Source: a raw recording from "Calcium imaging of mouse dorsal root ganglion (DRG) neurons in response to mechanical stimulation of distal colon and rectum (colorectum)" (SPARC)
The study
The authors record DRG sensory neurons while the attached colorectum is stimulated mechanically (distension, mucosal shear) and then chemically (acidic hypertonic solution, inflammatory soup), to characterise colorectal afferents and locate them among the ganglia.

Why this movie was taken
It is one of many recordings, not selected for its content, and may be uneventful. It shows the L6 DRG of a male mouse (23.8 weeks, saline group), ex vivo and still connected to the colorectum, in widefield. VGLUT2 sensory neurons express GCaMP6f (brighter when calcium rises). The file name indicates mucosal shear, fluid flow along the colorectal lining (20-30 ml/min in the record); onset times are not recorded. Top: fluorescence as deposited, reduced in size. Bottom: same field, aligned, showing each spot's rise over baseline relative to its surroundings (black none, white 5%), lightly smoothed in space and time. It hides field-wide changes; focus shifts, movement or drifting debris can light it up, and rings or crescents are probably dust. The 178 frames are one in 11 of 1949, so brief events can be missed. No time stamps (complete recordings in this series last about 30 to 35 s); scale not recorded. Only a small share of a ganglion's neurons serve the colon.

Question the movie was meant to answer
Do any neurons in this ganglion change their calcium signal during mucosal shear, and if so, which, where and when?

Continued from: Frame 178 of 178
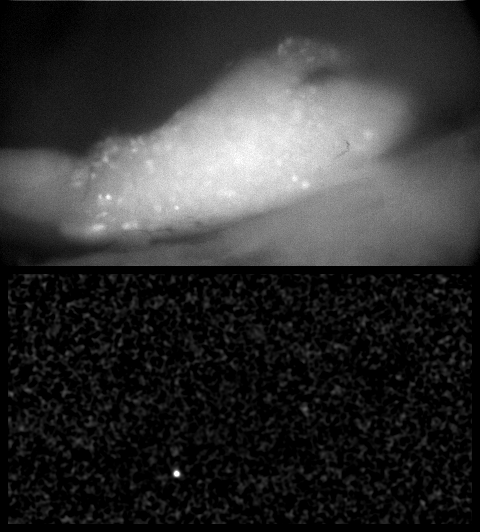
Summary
Dorsal root ganglion neurons carry signals from peripheral endings to the spinal cord. Spikes that invade the soma open calcium channels, so GCaMP6f reports firing with a lag. Assuming a 30 to 35 s recording, the crowded somata near the narrow end dimmed over the first 3 s, probably from settling focus or bleaching. Two neurons gave small, brief rises within about 5 s. At about 5 s the whole ganglion was jolted by a small fraction of a soma's width, then slid back over about 8 s; a similar jolt comes at nearly the same point in two other shear recordings, so it probably marks the flow starting. Signals below the marginal lobe rose with it and faded by about 12 s, while nearby shapes changed. On the opposite side, the first of the early neurons rose again at about 8 to 9 s, held, and had largely cleared by about 12 s. Its neighbour rose steeply at about 15 to 16 s, stayed high, then faded almost to baseline by the end. A smaller spot nearer the edge lit weakly from about 10 to 15 s, then climbed from about 18 s to the end. A smaller, opposite jolt at about 26 s may mark the flow stopping. Most other somata showed no clear transient.

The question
The movie answers this partly. Two neighbouring neurons on the side opposite the marginal lobe probably changed their calcium. The first rises in frames 5 to 9, again by frame 51, is high at frame 56, is a faint trace at frame 67 and is weakly raised around frames 97 to 105. The second rises by frame 88, is high at frame 105 and has nearly cleared at frame 178. The edge spot (frames 56 to 79, then 97 to 178) is probably a third, small neuron. Another soma rises briefly in frames 18 to 26 and faintly between frames 139 and 161. Only the signals below the lobe (frames 29 to 67) start with the first jolt, at frames 26 to 27, so they are the best timed candidates for a shear response and also the most exposed to movement. Two of the other sites were active before that jolt, and the longest responses began about 10 s or more after it, which favours spontaneous firing. Nothing proves that shear caused any change, because flow was not recorded. Frame sampling could also have missed brief responses.

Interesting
1. The soma below the lobe brightens by about 10% within a second of the first jolt. The shift itself is too small to explain this, and the signal stays high while the ganglion slides back. Yet neighbouring spots appear and vanish together, as tilt would cause. Somata in this patch also light during recordings of probable colorectal distension, when the ganglion moves too. Colorectal afferents that respond to both shear and distension are known in the mouse L6 ganglion [PMC6513768], but confidence in firing is low to moderate. A calcium-insensitive label and repeated flow steps would separate them.

2. The first neuron rises three times at one site, and its neighbour, about two cell widths away, only once. They peak several seconds apart and are both visible at frame 105, so one drifting cell is unlikely. They could share a target, but chance is possible. Coupling through satellite glia is less likely at this age: dye coupling of neurons to glia around neighbouring neurons was absent in 3-month mice and seen in 3 to 23% of neurons only from 8 months [PMC9916822]. Retrograde colorectal tracing and no-flow controls would test this.

3. The edge spot looks flat in the rise map only because it exceeds the display limit; in the raw fluorescence it keeps brightening, from about 8% to 14%. It is about 60% as wide as its neighbours and lit twice at the same site, which favours a small, tonically firing neuron over a settled particle. Confidence is moderate at best. A focal stack and blocking spikes with lidocaine would distinguish them.

